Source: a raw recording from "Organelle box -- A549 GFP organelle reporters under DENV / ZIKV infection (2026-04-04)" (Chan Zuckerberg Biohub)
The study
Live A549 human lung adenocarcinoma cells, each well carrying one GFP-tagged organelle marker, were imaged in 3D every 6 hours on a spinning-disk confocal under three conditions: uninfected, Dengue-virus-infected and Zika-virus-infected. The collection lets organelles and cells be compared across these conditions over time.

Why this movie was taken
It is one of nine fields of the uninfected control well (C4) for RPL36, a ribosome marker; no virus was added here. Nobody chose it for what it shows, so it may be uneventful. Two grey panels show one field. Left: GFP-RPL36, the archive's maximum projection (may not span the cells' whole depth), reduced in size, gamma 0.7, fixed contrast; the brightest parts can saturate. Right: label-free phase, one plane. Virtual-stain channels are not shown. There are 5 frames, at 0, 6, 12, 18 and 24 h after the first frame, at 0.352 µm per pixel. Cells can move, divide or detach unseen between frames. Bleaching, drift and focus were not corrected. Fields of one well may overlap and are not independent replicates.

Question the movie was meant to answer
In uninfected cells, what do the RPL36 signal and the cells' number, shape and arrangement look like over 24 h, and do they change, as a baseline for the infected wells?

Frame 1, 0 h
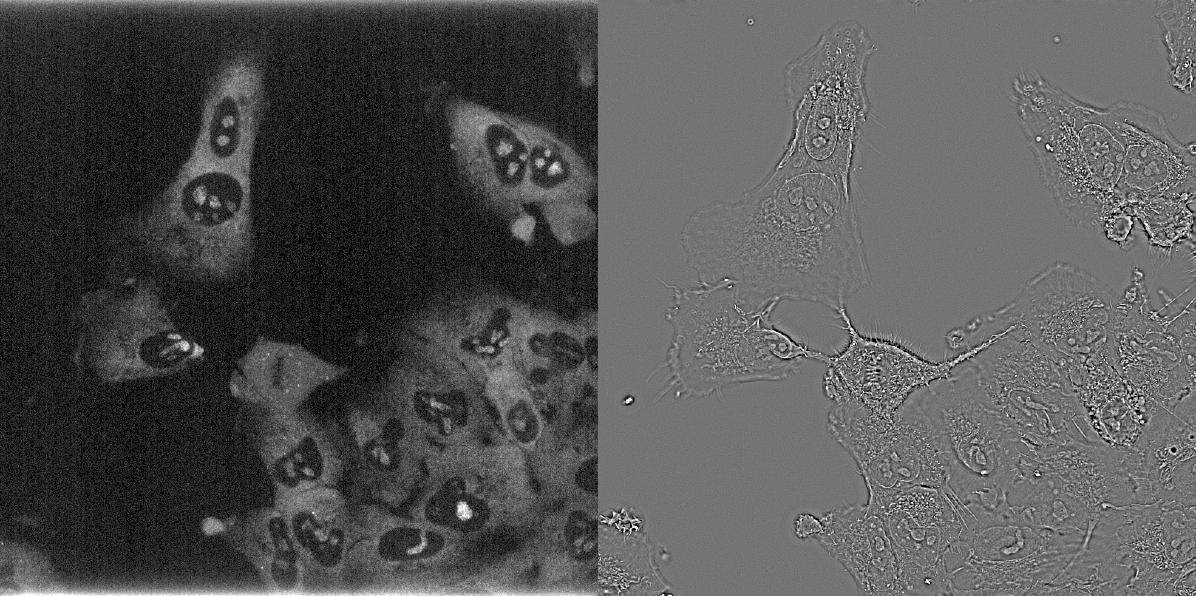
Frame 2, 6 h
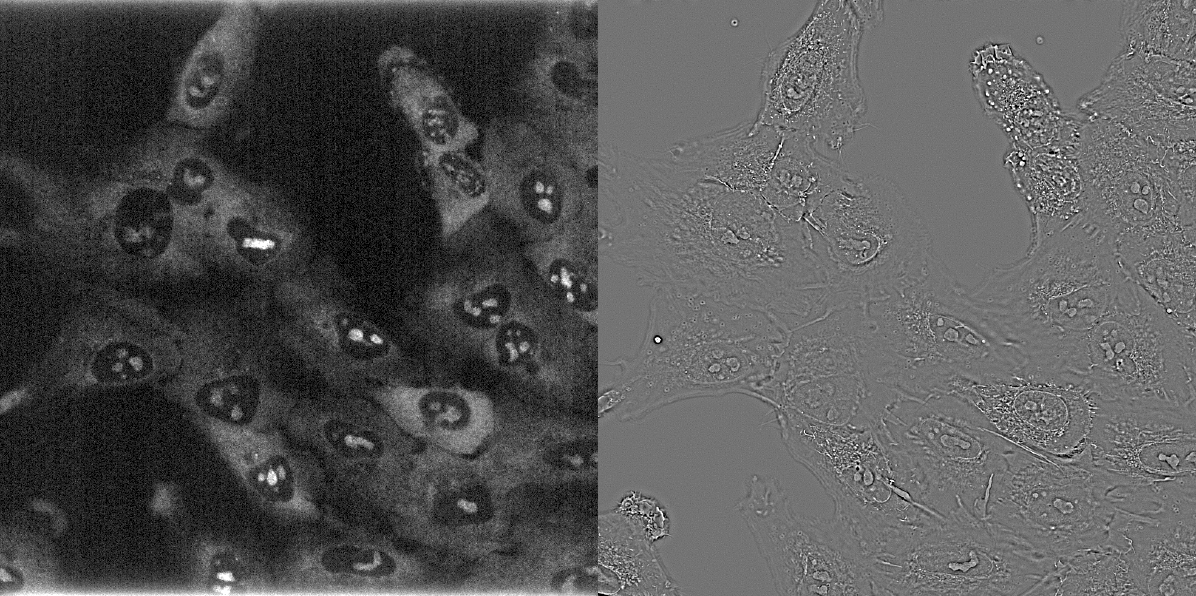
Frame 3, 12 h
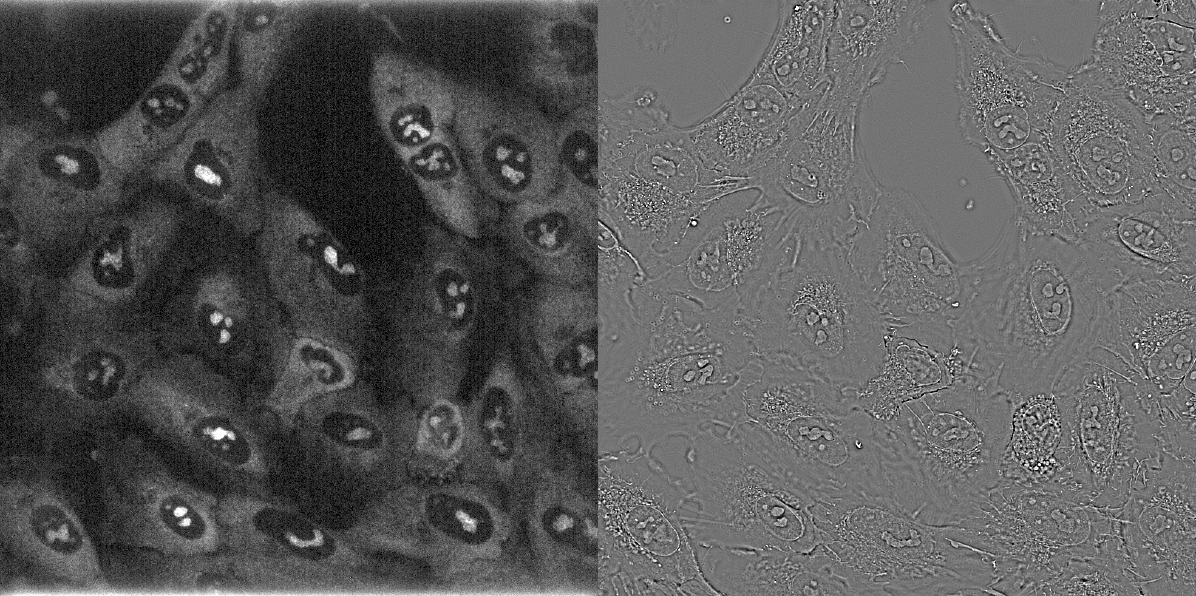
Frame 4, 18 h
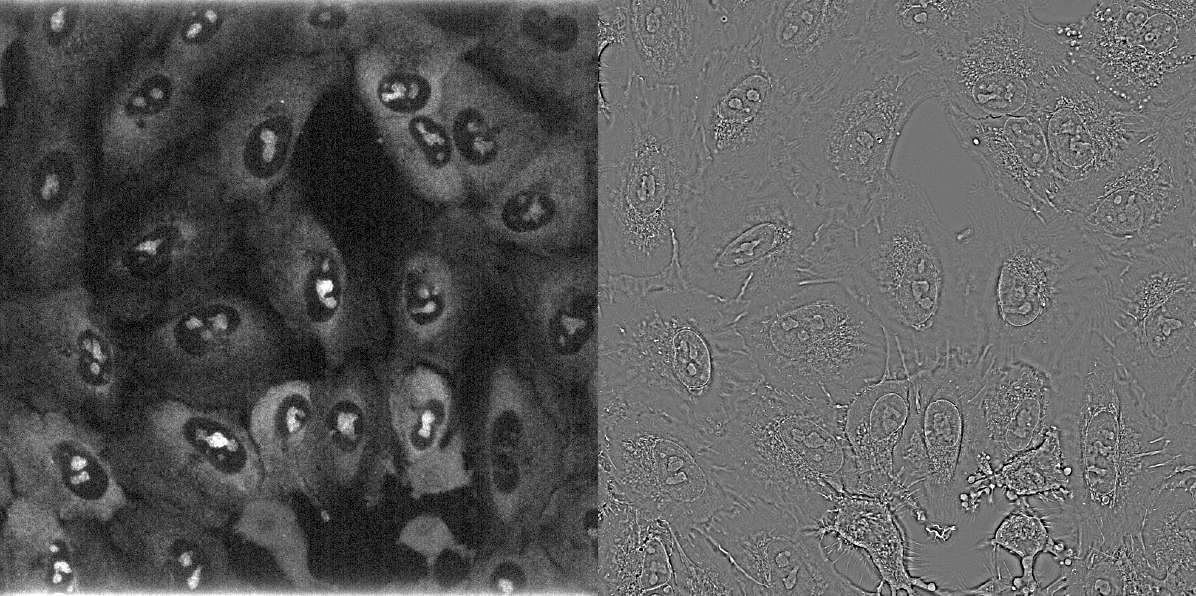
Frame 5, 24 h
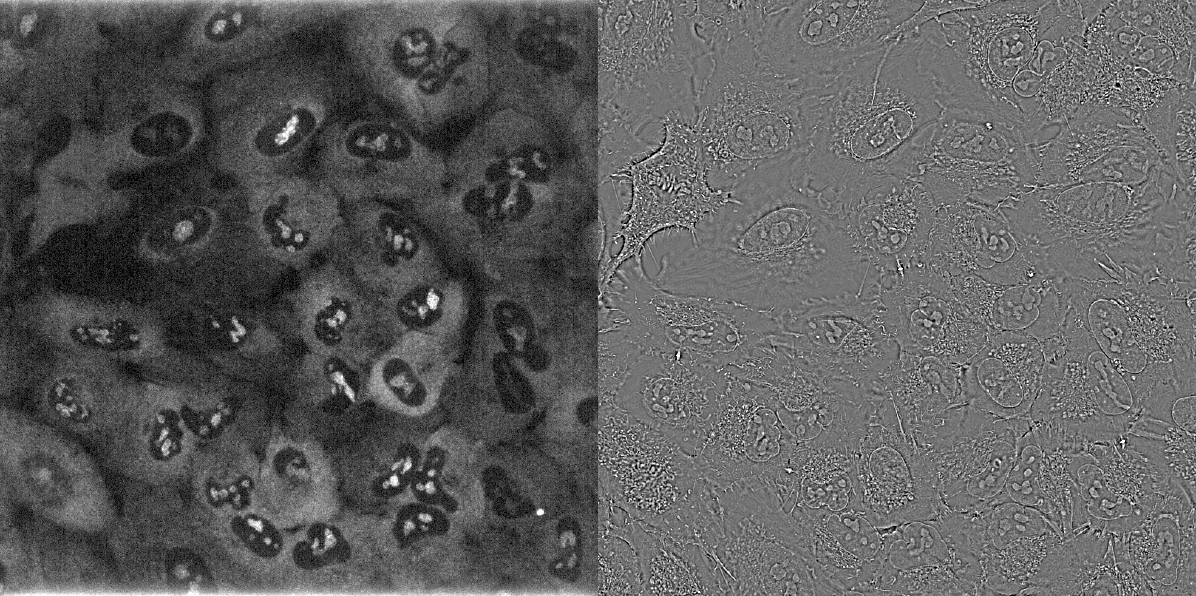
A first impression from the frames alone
Small nucleolar foci consolidate in a cell pair, and a similar pair at 0 h already had large nucleoli, so this could be reversible fragmentation rather than exit from mitosis. Seen: at 6 h both nuclei hold several to many small RPL36 foci. By 12 h they hold fewer, larger, brighter nucleoli, and this persists at 18 h. At 6 h the pair is also compact, granular in phase and speckled with dark holes in the RPL36 cytoplasm. At 0 h a side-by-side pair nearby has about three or four rounded nucleoli per nucleus, with blebbed, granular material beside it. Inference: if that pair is the same one, its nucleoli went from few and large to many and small and back without a visible division. That would weaken the recent-sisters reading in the notes and suggest a transient, synchronous stress or transcriptional event. Identity across the first 6 h gap is uncertain, and a division inside the gap could also produce the sequence. Known: both mitotic re-formation and inhibition of rRNA transcription change nucleolar number and shape.

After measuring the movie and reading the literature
Broken-up nucleoli in one cell pair
In one pair of touching, uninfected lung cancer cells the ribosome factories inside the nucleus looked faint and ragged at 6 hours and bright and merged by 12 hours; the pair may simply have divided shortly before, and images six hours apart cannot show whether it is the pair seen with intact nucleoli at 0 hours.

The deciding test, following the cells through the first 6 h with a chromatin marker or the z-stack, cannot be run on these frames. Whether this pair divided or only changed shape is therefore untested, and all that follows rests on one pair at one time point.

Nucleoli disperse at mitosis, re-form as small bodies in the daughters and merge over hours. The reader asked whether one pair instead broke up its nucleoli and rebuilt them without dividing.

What is seen: in 2 of 2 nuclei of the 6 h pair, RPL36 nucleoli are fainter and more ragged than in 9 of 9 other nuclei measured in this movie (contrast 2.1 and 1.9 against 2.9-3.9; raggedness 7.6 and 9.9 against 5.7-6.7). By 12 h the contrast is 3.9 and 2.9. The cells are compact and granular at 6 h and spread at 12 h. "Many foci" is weaker: median piece counts are 3 and 4, against 2-3 in the pairs at 0, 12 and 18 h.

Several results narrow this. A single undivided nucleus in another uninfected field has 6 pieces and raggedness 8.2, so fragmented outline is not special to this pair. One unpaired compact cell has the same low contrast (2.18), so a thick cell in a maximum projection may produce part of the look. Phase agreement and an overlay simulation argue against that being everything, but the projection cannot be excluded as a contributor.

The 0 h link is unproven. The pairs lie 21-24 um apart after a 16-17 px stage shift. Mean footprint brightness is similar, but a thick cell touching the 0 h pair is equally bright (0.265 each) and could be the mother; integrated GFP falls 23% from 0 to 6 h. Another touching pair at 6 h could be the 0 h pair, but is farther and dimmer.

One probable division elsewhere (1 of 1 examined, inferred) has a beaded cell margin like this pair's and nucleolar contrast that rises in both daughters afterwards, but only one daughter was ragged. The 6 h pair's nuclei do not grow by 12 h, against early G1.

Recent sisters remain first (about 45%), the same pair retracting second (about 35%, true reversible fragmentation about 10%), other causes the rest. None of 5 other movies shows a tracked reversal. The record is silent. Falling nucleolar number and rising size after mitosis is published (PMC6879204); limited adhesion reportedly promotes fusion instead (PMC8981897, abstract).

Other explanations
(1) Same pair at 0 and 6 h, transiently retracted and then re-spread, about 35%, of which true reversible nucleolar fragmentation or a transcriptional event about 10%. For: nearest pair, about 21-24 um away after a stage shift of 16-17 px (two specks: dx -16, dy +1, r 0.88; dx -17, dy 0, r 0.58); summed nuclear area falls only from 429 to 358 um2; mean GFP in hand-drawn footprints is similar (0.257, 0.239, 0.253 at 0, 6, 12 h). Against: integrated GFP falls 23% (2230 to 1719) and area 17% (1075 to 893 um2) from 0 to 6 h, with the 0 h polygon cut by the frame edge and maximum projections not conserving signal; the thick neighbour is equally bright, so brightness does not favour identity; local cytoplasm readings vary widely within one pair (12 h: 0.179 and 0.316). (2) Optical/compact-cell effect, overlapping with either identity: 1 unpaired compact cell (field 2) has contrast 2.18 and raggedness 7.2, close to pair A's upper nucleus, with no division visible. Against it as the whole cause: phase agrees, and the overlay simulation did not give the lower nucleus's raggedness at normal spot area. (3) The 0 h pair moved elsewhere: touching pair B at 6 h (3 and 3 pieces) is a candidate, but about 53 um away and dimmer (0.138). This supports recent sisters by elimination, and is untested. (4) Prophase, early damage or other, about 20% with a purely optical cause; against prophase, there are two nuclei, not four, at 12 and 18 h.

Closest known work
Nearest opened: PMC6879204 (passages): HeLa nucleoli at 1.5 h and 3 h after mitosis and at G2/M; number per nucleus falls and mean area rises, and coalescence takes hours. Same: consolidation over hours. Differs: HeLa, NPM marker, known mitotic time, z-stacks; no reversal in undivided cells in the passages read. It cites Savino et al. 2001 (not opened). What would be left as new is only spontaneous, synchronous reversal without division, which is not shown here. PMC11169520 (opened, passages): label-free live imaging of nucleolar breakdown and genesis at mitosis, drug-induced necklaces, A549 nucleoli; no spontaneous reversal in the passages read. PMC7397901 (opened, passages): pre-nucleolar bodies in telophase; RPL13 in nucleoli and cytosol. PMC8981897 (abstract only): limited adhesion in keratinocytes promotes nucleolar fusion, the opposite of fragmentation on retraction. PMC3595268 (abstract only): UV disintegrates the nucleolus, a deliberate insult.

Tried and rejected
Piece counts as the main measure: unstable. Peak counts: noise-dominated. Raggedness as a mark of recent division: rejected, since an undivided nucleus scores 8.2. GFP brightness as an identity test: rejected, since the thick neighbour matches the 0 h pair. Integrated GFP: confounded by projection, thickness and frame edge. Pure noise/overlay as the whole cause: not supported, but the simulation used one small cytoplasm patch and no real z-stack. The mitotic-looking 0 h cell near (275,395) as mother: judged too far (about 100 um). Not runnable: z-stacks, virtual nuclear stain, finer time sampling.

